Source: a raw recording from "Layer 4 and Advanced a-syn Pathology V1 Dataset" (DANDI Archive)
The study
Alpha-synuclein preformed fibrils, which seed Lewy-like aggregates, were injected into mouse primary visual cortex (V1). Neuronal calcium was then imaged in vivo, in layer 4 at 3-6 months and in another mouse line at a later stage.

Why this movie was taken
It is one of many runs collected to follow V1 activity after injection. Live Scnn1a-Cre:GCaMP8s mouse 1085, 4 months after injection; the file does not say whether it received fibrils or was a control. The run is labelled DG, read as drifting gratings; stimulus times are not stored. Two-photon imaging of GCaMP8s, targeted mainly to layer 4 excitatory neurons: brighter when they fire; aggregates are not labelled. Left: fluorescence, fixed contrast. Right: same field, dF/F above each pixel's 30th percentile in this clip, 0% (black) to +154% (white); fine speckle is noise, embossed edges are tissue motion. The clip lasts 59.6 s, 150 frames of 0.4 s (four 10 Hz raw frames averaged), cut from raw frames 35-634 of 1500; brief events are blurred. Frames rigidly aligned (shifts up to 6 px) and smoothed; bleaching uncorrected. Scale not recorded; orientation may be rotated or mirrored.

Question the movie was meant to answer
Which labelled V1 cells change in calcium signal during a visual stimulation run, when, and how strongly?

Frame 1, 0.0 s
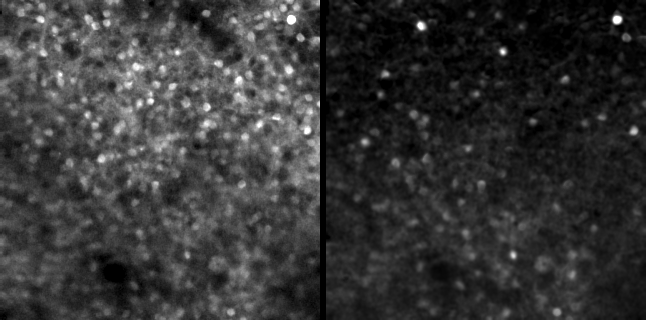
The cells here are mainly layer 4 excitatory neurons of mouse V1, the cortex's main entry point for visual input from the thalamus. Thalamic axons and neighbouring layer 4 cells excite them, while local inhibitory interneurons, unlabelled here, restrain them. Spikes let calcium in through voltage-gated channels; GCaMP8s binds it and brightens, then dims as calcium is cleared. Drifting gratings, if shown, should recruit different cells depending on their receptive fields and orientation preference. Seeded alpha-synuclein could disturb synaptic drive or excitability, but this mouse's treatment is unknown and aggregates are invisible, so one run cannot reveal a disease effect.

Activity is sparse at this moment. Many packed somata are visible in the fluorescence view, yet only a handful stand far above their own low level in dF/F, scattered among quiet neighbours, and a few dozen are modestly raised. Resting brightness is therefore a poor guide to firing, since it also reflects indicator expression and focus. Haze between somata probably comes from labelled dendrites, axons and out-of-focus cells; its slight dF/F lift could be neuropil activity or early-clip fluorescence not yet bleached. The rounded dark gap and the oblique dark band are probably blood vessels, which exclude the indicator.

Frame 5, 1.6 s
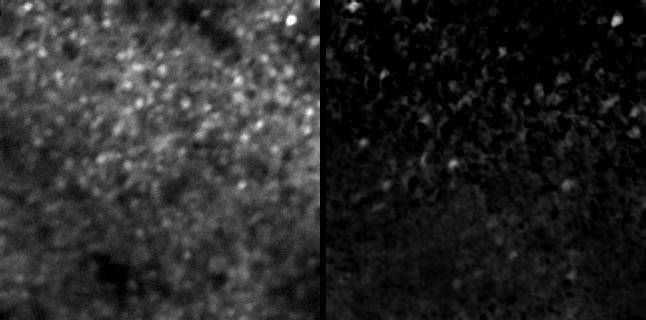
Layer 4 probably shows a brief shared rise that then ebbs, while brain movement blurs its end. At 0.4 s the haze and many somata brighten together, most strongly in the sparser region, and they dim steadily through 1.2 s, before the strongest blur. Common input or arousal could do this; in other work locomotion raises visually driven V1 activity, layer 4 included (PMC5030095). Alignment already slips at 0.4 s, however, so part of the rise may be optical. By 1.6 s somata blur and paired bright and dark edges surround cells, as expected if tissue slides sideways and partly out of focus, so this last drop should not be read as the network falling silent. Even a cell that stayed bright in the deeper-toned, sparser part of the field until 1.2 s dims abruptly with this blur.

Within this, a few neurons seem to take turns: one brightens by 0.4 s, a near neighbour by 0.8 s, and another by 1.2 s that still stands out at 1.6 s. These compact, staggered rises are probably brief spike bursts from different synaptic drive, although motion makes their sizes uncertain. The haze's fall is too fast for gradual bleaching alone.

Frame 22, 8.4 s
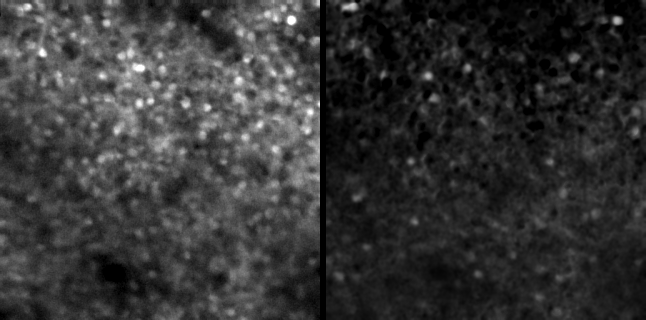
Layer 4 settles back into focus by 2.8 s and then goes through a modest shared swell of activity. From about 4.0 s the haze and many somata rise together and stay raised through 8.0 s; mean fluorescence grows about 16% from 3.2 to 4.8 s while somata stay sharp and in place, so depth movement is a poor explanation. Shared neuropil activity is likelier: in layer 2/3 of V1, gratings drive neuropil more reliably than nearby somata (PMC5519560). It is not a tight burst, because only a few neurons are strongly raised and each keeps its own time course. One in the densely packed part rises by 3.2 s, peaks near 4.8 s, eases and partly recovers by 7.6 s. Another, in the sparser part, is strongest around 4.8-6.0 s. Without stimulus times, tuned responses and spontaneous firing cannot be told apart.

A few cells stay bright for seconds. In V1, GCaMP8s fluorescence half-decayed within a median of 0.14 s after gratings ended (PMC10060165), so they probably keep firing. The sparse-region cell's recovery supports motion as a cause of its earlier dimming.

At 8.4 s focus shifts again: somata blur and one long-bright neuron fades by more than half, so neither its loss nor the extra lift in haze is reliable.

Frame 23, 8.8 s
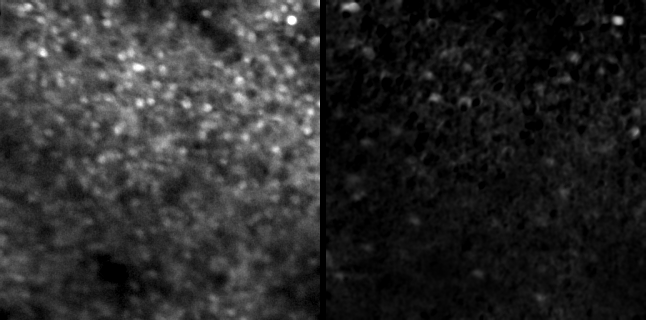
Layer 4 has probably not fallen silent in this 0.4 s. The tissue most likely remains displaced in depth, because the haze and many modestly raised somata dim together across both the dense and sparse regions, while many cells appear as dark holes below their own baseline. A real drop in neuropil activity could add to this: GCaMP8s is fast enough to lose part of a brief signal in 0.4 s. The lifted haze at 8.4 s could therefore have included some shared synaptic activity, but one frame during motion cannot separate the two.

A few neurons resist the dimming: the bright cell near the field's edge, the bright spot at the opposite corner, and a soma farther down that first edge, which holds its signal while its neighbours fade. These cells probably still carry raised calcium from continued firing, although a soma that stays better in focus would look the same.

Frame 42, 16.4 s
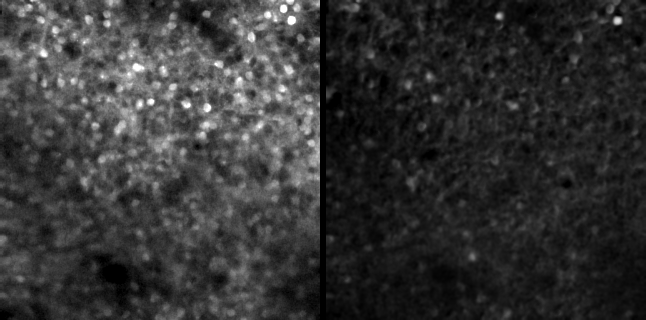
Layer 4 is back in focus by 10.0 s, and its active set turns over cell by cell, without a population burst. Two somata toward the sparser region are bright at 10.0-11.2 s and largely faded by 12.8 s. As they fade, a neuron beside the oblique vessel rises by 12.8 s, comes close to the top of the dF/F range by 13.2 s and holds there to about 15.2 s, probably by repeated spiking, before easing by 16.4 s. A dense-region neuron brightens more briefly, peaking near 15.6 s. One of the earlier pair is now a dark hole, below its own baseline; it probably fires often enough to keep that baseline high and has now gone quiet. The bright edge neuron stays raised throughout, consistent with sustained firing.

The haze is low at 10.0-10.8 s, lifts by 12.8 s, dips at 13.2-13.6 s and is mostly raised from 14.4 to 16.4 s, while somata stay sharp. This makes shared neuropil activity, perhaps from common input or arousal, more plausible than for the earlier blurred lift, though slight depth shifts remain possible. Whether gratings drove either change is unknown.

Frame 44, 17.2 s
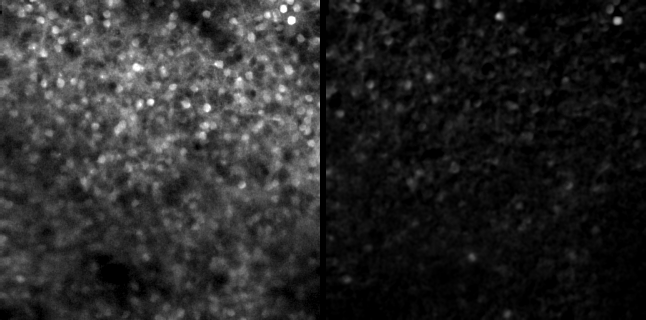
One layer 4 neuron has probably resumed firing. The soma seen as a dark hole toward the sparser region stays below its baseline through 16.8 s, then rises above it by 17.2 s, when it also stands out in fluorescence. Calcium entry during spikes can brighten GCaMP8s this fast, so the return fits the idea of an often-active cell that had paused. Its nearest neighbours show no matching rise, so shared input to the whole patch is unlikely.

Meanwhile the haze falls across the field, slightly by 16.8 s and sharply by 17.2 s, about a tenth of mean fluorescence in all. A soma in the dense region that was bright at 16.4-16.8 s also fades, while the bright edge neuron stays raised. Somata stay sharp and in register throughout, so declining shared neuropil activity explains the drop better than depth movement. The rounded vessel's outline softens too, as expected when there is less haze around it to stand out against.

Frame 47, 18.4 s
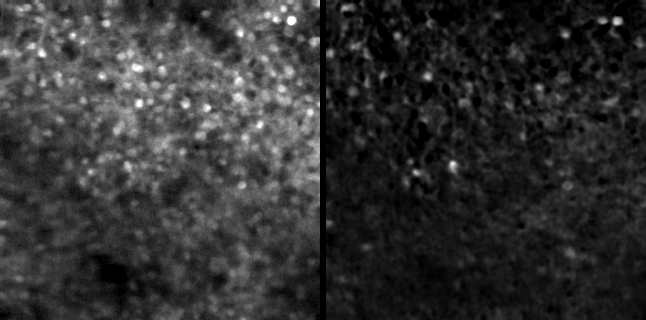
Most of layer 4 stays quiet through 18.0 s, and the abrupt change at 18.4 s is probably tissue moving in depth rather than a network burst. Somata in the dense region turn into dark holes beside newly bright cells and edges, a steadily raised cell near the oblique vessel vanishes, and the haze lifts across the field, all within 0.4 s. One of the bright edge pair also dims while its partner stays bright, as expected if a different slice of cells enters focus. Shared synaptic drive could add to the haze but cannot be separated here.

Before that shift, the neuron that resumed at 17.2 s, at the border of the sparser region, brightens further by 17.6 s and holds through 18.0 s without matching neighbours, so its firing continues. It looks ring-like at 18.4 s, perhaps because the plane now cuts its GCaMP-poor nucleus. Two somata elsewhere along that border, only faintly raised before, flare at 18.4 s; firing is possible, but focus could exaggerate it. The haze stays low in the same sharp plane through 18.0 s, so the 17.2 s drop was probably a lasting fall in shared activity.

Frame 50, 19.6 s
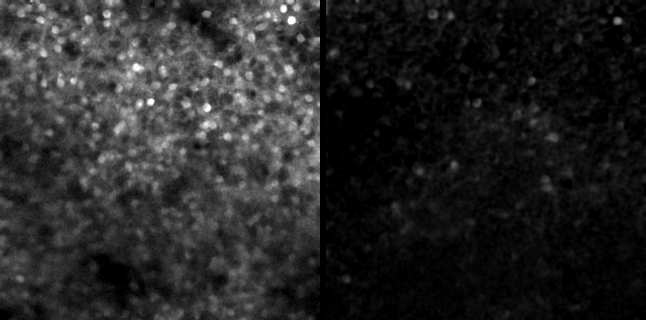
Layer 4 returns to its sparse activity as the tissue settles back into place. Somata smear at 18.8 s, partly recover by 19.2 s and are sharp at 19.6 s, when the dense region's dark holes largely disappear and the haze drops. This reversal supports displacement as the main cause of the 18.4 s change, though some shared synaptic activity may have ended too.

The bright edge neuron is still raised but declines steadily, from about 115% at 18.4 s to 73% at 19.6 s, so its long firing is probably slowing. Its partner reappears in fluorescence with focus but is now only weakly raised, so its loss was partly optical and partly a real decline. Of the two border somata that flared at 18.4 s, the brighter fades gradually and both remain weakly raised in the sharp view. Some real firing is therefore likely, with motion exaggerating its size.

The ring-like neuron is now a dark hole below its baseline, so its firing episode has probably ended. Two adjacent somata are modestly raised beside it, and another farther into the dense region emerges by 19.2 s and persists. These are probably separate responses, but blur hides their onsets.

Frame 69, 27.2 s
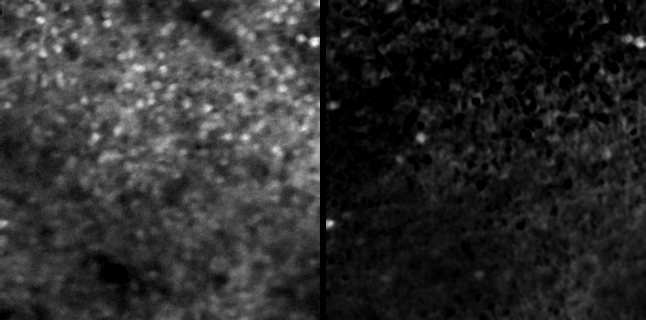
Layer 4 passes through a near-silent spell and then recruits cells in a shared step, one very strongly. From 20.0 to 22.8 s almost every soma and the haze sit at or below baseline while somata stay sharp, so a genuine lull in shared input is plausible. The long-raised edge neuron has dropped back by 20.8 s, ending its sustained response. Its diamond-shaped neighbour is only weakly raised during the lull, then jumps at 23.2 s, reaches the top of the dF/F range by 24.8 s and holds at 26.0 s. GCaMP8s would decay within that time, so repeated spiking probably keeps loading the cell with calcium. The haze and several other somata lift at 23.2-23.6 s too, in the same plane, including a dense-region cell that peaks near 24.8 s, so common input or arousal probably ends the lull.

A compact cluster near the sparser region lights up by 24.8 s and strengthens by 26.0 s; its irregular outline suggests adjacent cells, or one soma with its dendrites. By 26.4-26.8 s it, the diamond-shaped cell and the haze all sink.

At 27.2 s, smeared somata and many dark holes indicate renewed tissue movement. One compact spot of the cluster persists, but the doubled signal at the diamond-shaped cell and the flare at the opposite margin may be displacement rather than new firing.

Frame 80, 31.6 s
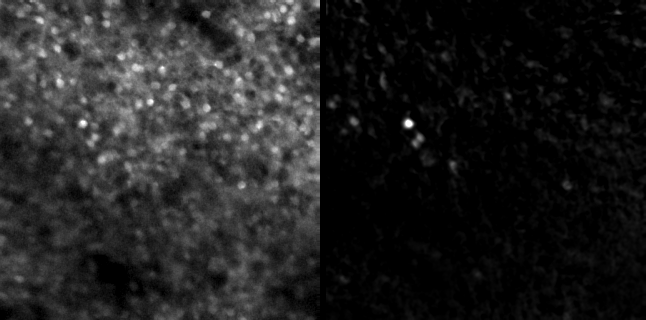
Layer 4 keeps handing activity from cell to cell, most clearly in the cluster at the border of the sparser region. Its compact soma is strong at 28.0 s; an adjoining lobe joins it by 29.6 s and remains in the clearer view at 30.8 s, so these are probably two neighbouring neurons. A third, slightly apart, is faint at 30.8 s and intense by 31.6 s as the pair fades. Shared local input or mutual excitation could link them, as could coincidence.

At 28.0 s, a brief return to focus reveals scattered active somata, including one in the dense region and one beside the oblique vessel. Both are weak by 30.8 s, but blur hides when they declined. The margin cell stays bright through 29.6 s, then fades.

The edge pair is resolved as two raised somata at 28.0 s, so its doubled signal at 27.2 s probably included real firing by both; by 31.6 s both have largely subsided. The opposite-margin flare vanishes with refocusing, supporting displacement.

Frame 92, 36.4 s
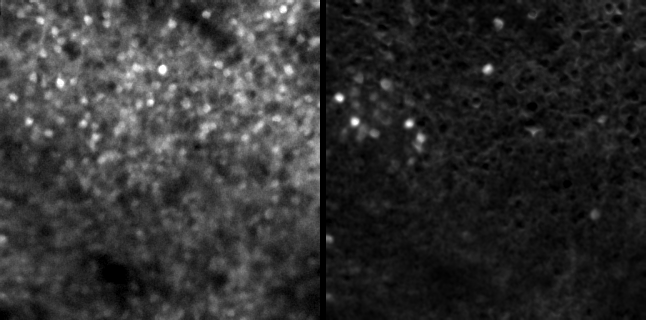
A local group of layer 4 neurons is now firing for seconds, without a field-wide burst. The third cluster cell stays near the top of the dF/F range through 35.6 s and eases by 36.4 s, while a separate dense-region neuron rises by 32.4 s and holds. GCaMP8s would largely decay within that time, so both probably keep spiking. The adjoining pair also stays moderately raised, so it had weakened at 31.6 s rather than switched off.

Beside the cluster, toward the nearby field edge, several somata become raised by 32.4 s. One strengthens gradually, while another appears only by 34.8 s and is intense by 35.6 s. Nearby V1 neurons often share visual-field input, so common thalamic or recurrent drive is plausible. Their different onsets and persistence in the sharp, low-haze view at 33.2-34.0 s argue against focus alone.

A neuron beside the oblique vessel also emerges by 34.8 s. At 36.4 s, dark holes and lifted haze across the dense region suggest renewed tissue displacement, yet the main active cells persist.

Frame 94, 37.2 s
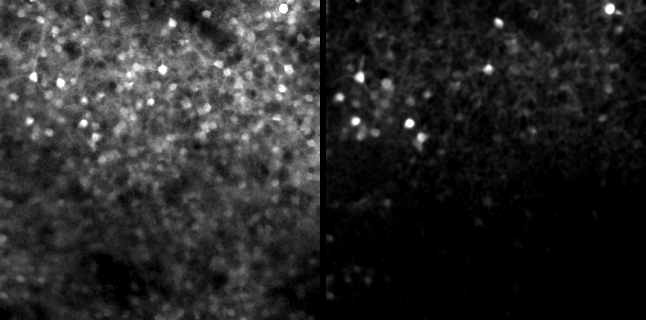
Layer 4 keeps its local group firing and adds more neurons as the tissue returns to focus. The third cluster cell is strong again at 36.8 s and 37.2 s, so the easing I noted at 36.4 s was probably optical. Its adjoining pair and one of the somata toward the field edge also persist, while another there fades somewhat, suggesting that each cell follows its own time course.

A nearby neuron newly stands out by 37.2 s, with signal extending from its soma into a thin process. This is probably a calcium-loaded dendrite, perhaps filled by back-propagating spikes. A corner neuron beyond the oblique vessel also becomes intense, and the one beside the vessel strengthens. Their rises exceed most refocused neighbours, so firing is likely, although blur at 36.8 s hides the onsets.

The dark holes largely disappear, which supports displacement rather than a network-wide silence. The haze splits by region: it sinks to baseline in the sparser part, where a weakly raised soma also vanishes, but stays lifted across the dense region in the sharp view, with more somata modestly raised than before the blur. Shared synaptic drive to the dense region is therefore plausible, beyond the local group.

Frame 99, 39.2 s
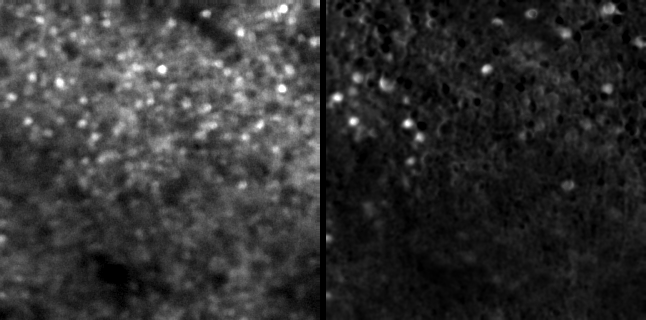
The local layer 4 group keeps firing, but its members follow separate time courses, so shared drive does not lock them together. The neuron with the filled process fades steadily from 37.6 s to 38.8 s yet stays about twofold above baseline, and its process is lost by 38.4 s. GCaMP8s left to decay would fall faster, so with somata still sharp this looks like spiking slowing rather than stopping. Its neighbour at the field edge strengthens by 38.4 s, and a broader soma nearby also grows. The third cluster cell and one group member stay intense through 38.8 s, so both probably keep spiking.

A small soma beyond the cluster emerges by 37.6 s and gradually strengthens, while another rises across the oblique vessel by 38.0 s. These scattered recruits suggest separate inputs.

On top of them, the haze and many somata lift together by 38.4-38.8 s, about 18% in mean fluorescence from 37.6 s, while somata are at their sharpest. Shared neuropil activity is therefore the likely cause. The dark holes and blur at 39.2 s are different and indicate displacement, so the corner cell's sudden dimming then is probably mostly optical.

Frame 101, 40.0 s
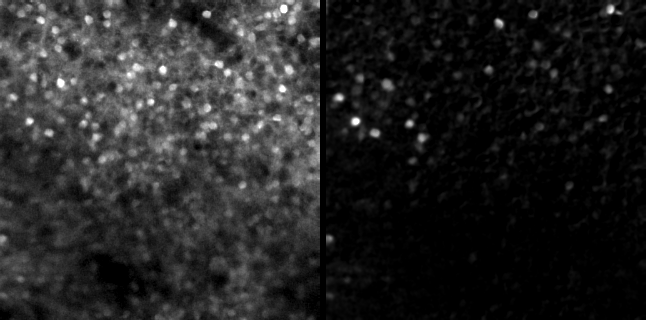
Layer 4 keeps its local group firing as the tissue settles back into focus, and one of its moderate members is strengthening. This soma, on the side toward the sparser region, had been raised by roughly half to four-fifths for several seconds, is barely visible in the blur at 39.2 s, is clearer at 39.6 s and is bright in both views by 40.0 s, above its earlier level. Refocusing explains part of the return, but the extra rise suggests faster spiking. Beside it, the most intense neuron stays bright throughout, consistent with continued firing.

The brightest cluster cell instead weakens even as focus improves, so its spiking is probably slowing while calcium is cleared. Its neighbour changes less, again suggesting separate input or excitability.

Near the oblique vessel, one neuron partly recovers by 40.0 s and the corner cell regains much of its intensity, supporting an optical cause for its dimming. Another bright soma across the vessel fades with refocusing; it had begun to rise in the sharp view at 38.8 s, so displacement probably exaggerated real activity. The dark holes and haze also clear, again pointing to displacement rather than sudden network silence.

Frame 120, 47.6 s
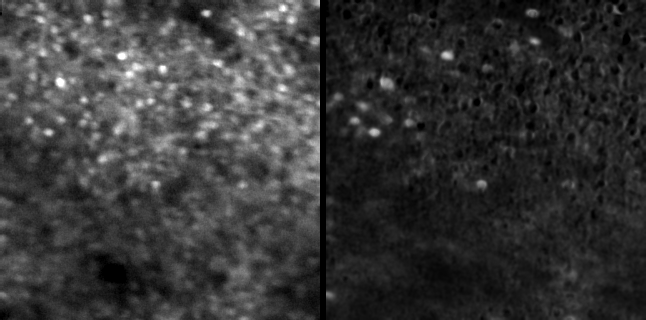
Layer 4 now swings up and down together while individual cells keep their own time courses within the swing. The haze and many somata are raised at 40.4-41.2 s, sink at 42.0 s, rise at 42.8-44.8 s, sink at 45.2-46.0 s and rise again from 46.4 s. Somata stay sharp and in place, and mean fluorescence changes by about 15-28% each way, so bleaching or depth movement explains this poorly. Common excitatory input or arousal is likelier; gratings could pace it, but stimulus times are missing.

The strengthened group member stays intense through 46.4 s, probably by continued spiking, while its previously most intense neighbour declines from 44.8 s. The third cluster cell peaks at 41.2 s, weakens at 42.0 s, peaks again at 42.8-44.4 s and has faded by 45.6 s, suggesting repeated bursts, so its weakening at 40.0 s was a pause. One dense-region cell eases after 41.2 s, another is strongest at 42.8-44.0 s, and a neuron beyond the vessel peaks near 41 and 44.4 s.

By 46.4 s three separate neurons stand out: one at the sparser border, one in the dense region and one beyond the vessel. All persist at 47.6 s, despite blur. The dark holes and corner-cell loss then probably reflect displacement, which adds to a haze already lifted in focus.

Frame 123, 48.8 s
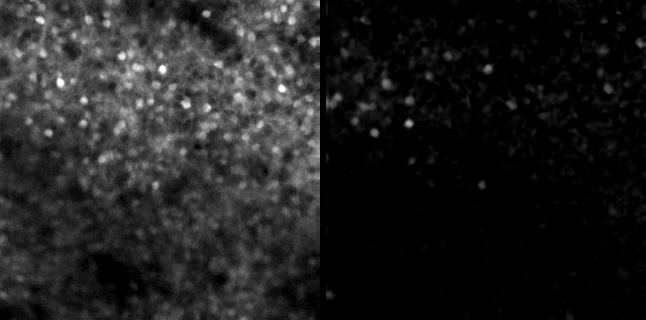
One layer 4 neuron fires a probable fast burst while the previously active cells wind down. This is the third cluster cell again: it is moderately raised at 47.6 s, near the top of the dF/F range at 48.0 s, and eases through 48.4-48.8 s. The tissue stays smeared during its rise and no neighbour matches it, so rapid calcium entry is likelier than displacement alone. Coming after its bursts of the preceding seconds, it suggests a cell that keeps firing in bouts.

The dense-region neuron from the last note dims stepwise from 48.0 s, and two cells beside the oblique vessel are nearly lost by 48.8 s. The sparser-border cell and much of the local group also weaken even as somata sharpen, suggesting slower spiking, although the blurred frames may have inflated their earlier signals. Another dense-region soma instead strengthens and stands out in fluorescence by 48.8 s, so it is probably active.

The haze sinks in the sparser region before focus returns, so some shared neuropil activity may be ending; the dark holes clear only with refocusing, consistent with displacement.

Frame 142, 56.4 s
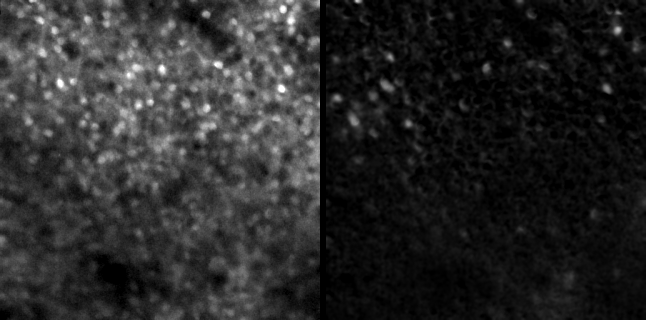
Layer 4 first falls nearly silent, then recruits more widely. At 49.2-49.6 s the haze and almost all somata sink, with somata still recognisable, so a shared lull is plausible. By 50.0 s two adjacent members of the local group strengthen while the third cluster cell fades from its burst. Both stay raised through 55.2 s, probably by repeated spiking. Another dense-region soma stands out at 51.2 s, and one isolated sparser-region neuron at 52.8 s; each has largely faded about a second later, consistent with short bursts.

After another shared dip at 53.2 s, in sharp focus, two neurons beyond the oblique vessel become intense by 54.0 s, one easing by 55.2 s while the other holds. A group neighbour flares and the third cluster cell fires again, now in sharp focus, which supports its earlier burst as real activity. Many dense-region somata are also modestly raised, so common visual input or arousal is plausible, though their unequal time courses argue against one synchronous burst.

Most of these cells ease from 55.6 s while still sharp. At 56.4 s smeared, elongated somata and dark holes indicate displacement, so the dimming then is part real decline and part optical.

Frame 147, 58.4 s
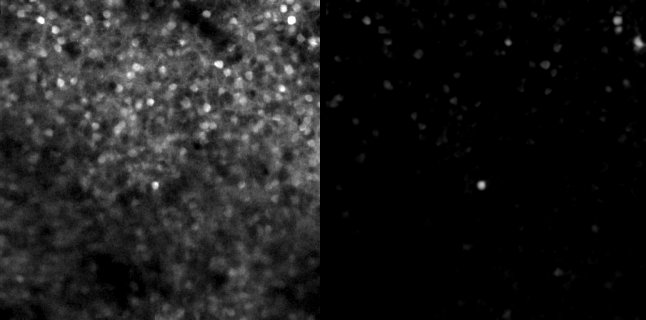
One layer 4 neuron at the border of the sparser region fires a probable strong burst while the local group winds down. This is the same border soma that was active at 46.4-47.6 s. It is faint at 57.2 s, near the top of the dF/F range by 57.6 s, and bright in both views before easing slightly by 58.4 s. It keeps its signal in sharp focus and has no matching neighbours, so rapid calcium entry followed by the start of clearance fits better than displacement.

Beyond the oblique vessel, an edge neuron is intense from 57.6 s and stays so, probably by continued spiking, while another nearby fades stepwise. The edge neuron that stayed raised for the first 19 s is climbing again, from about 20% at 57.2 s to 80% at 58.4 s. A dense-region soma bright from 56.8 s is almost lost by 58.0 s; it fired repeatedly in sharp focus at 32-44 s, so this is more likely a short burst ending than a cell from another plane.

The dark holes clear by 58.0 s as somata sharpen, again mainly optical. The haze and the local group, however, stay low in focus, so the dimming at 56.4 s probably included a real decline in firing.

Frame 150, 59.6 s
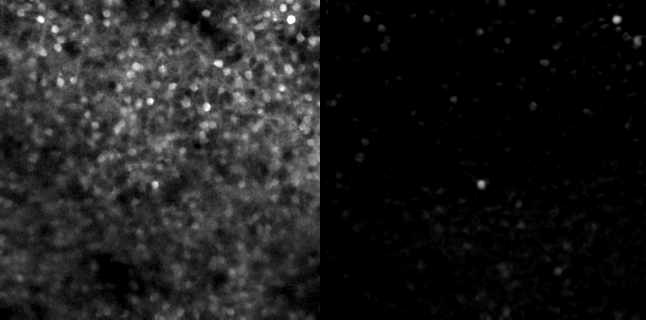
Layer 4 ends the clip with sparse firing, and the border neuron is probably still spiking. Its soma stays strongly raised from 58.4 to 59.6 s, weakening only slightly, whereas GCaMP8s left to decay would have lost most of its signal in that time. I read its slight easing at 58.4 s as the start of clearance; a sustained or repeated burst now fits better.

The edge neuron that dominated the first 19 s keeps climbing, to about 110% at 59.2 s, and eases to 80% at 59.6 s, so it has probably entered a second firing episode after a long quiet period. Beyond the oblique vessel, the intense edge neuron near it dims by 59.2 s and further by 59.6 s, and a small adjacent partner fades. With somata still sharp, this looks like separate firing histories rather than shared loss of focus. Two dense-region somata rise modestly around 59.2 s and ease by 59.6 s, possibly brief, weak responses.

A faint, patchy lift spreads through the sparser region from 58.8 s while the dense region stays dark. Local neuropil activity is possible, but a slight depth shift or noise could explain it.

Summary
Layer 4 excitatory neurons combine thalamic and recurrent input under local inhibition. Their spikes admit calcium, which brightens GCaMP8s until the calcium is cleared. Strong activity here stays sparse and passes from cell to cell, riding on weaker shared swings of haze and many somata. A swell at about 4-8 s accompanies an edge neuron that stays raised until 19.6 s. A near-silent, sharply focused spell from 20.0 to 22.8 s ends in a shared step at 23.2 s, when a diamond-shaped neuron jumps toward the top of the dF/F range. A compact cluster follows, and its third cell is intense by 31.6 s. Neighbouring somata join it from about 32 to 47 s. Shared dips at 42.0, 45.6, 49.2 and 53.2 s separate periods of wider recruitment, and a border neuron dominates from 57.6 to 59.6 s as the opening edge neuron returns. Tissue displacement causes the smearing and dark holes (8.8, 18.4, 27.2, 47.6, 56.4 s) and alters the haze then, but many haze changes of 10-28% occur in stable focus and are probably shared neuropil activity.

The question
The movie answers this partly. It shows which cells change and roughly when: the long-raised edge neuron (0-19.6 s, again from 57.6 s), the diamond-shaped neuron (23.2-26.4 s), the third cluster cell (31.2-45 s in repeated bursts, again at 48.0 and 54-55 s), the group beside it (32.4-47 s) and the border neuron (46.4-47.6 and 57.6-59.6 s). The strongest approach or reach +154% dF/F; most others are modest or near baseline. Strengths are only approximate, because the baseline comes from the clip itself, haze overlaps each soma, and motion distorts it. Without stimulus times, none of these changes can be assigned to gratings, and tuning cannot be measured. With treatment unknown and aggregates invisible, the movie says nothing about synuclein.

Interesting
1. Adjacent neurons in the cluster and nearby group become active over overlapping seconds (28-47 s) but start and stop separately. With the shared signal removed, active cells within about a fifth of the field of each other are slightly more correlated than shuffled cells (about 0.08 against 0.01, p = 0.003). They may share thalamic or recurrent input, with different tuning or excitability. Confidence is moderate for the grouping, low for its cause. Correlations across all runs with stimulus times would test it; holographic stimulation of single members would test connections.

2. The border neuron is strong at 46.4-47.6 s and again at 57.6-59.6 s, and the opening edge neuron returns after almost 40 s near baseline. They could prefer recurring stimuli or fire spontaneously in bouts. Confidence is high that both are active in sharp focus at the end, low about tuning. Trial-aligned averages over the full run would decide.

3. The shared swings carry a weak rhythm of about 4 s (p about 0.02 against drifting noise). Three of four other drifting-grating clips show a similar period at similar timing relative to the start of the run, though one of the three is borderline; the fourth does not. In a spontaneous clip from this mouse it is not significant and is out of step. A repeating stimulus could pace neuropil this way; in layer 2/3 gratings drive neuropil reliably (PMC5519560). Arousal could do so too. Confidence is low to moderate. Stimulus, running and pupil records, plus a calcium-independent second fluorophore, would separate vision, behaviour and focus.

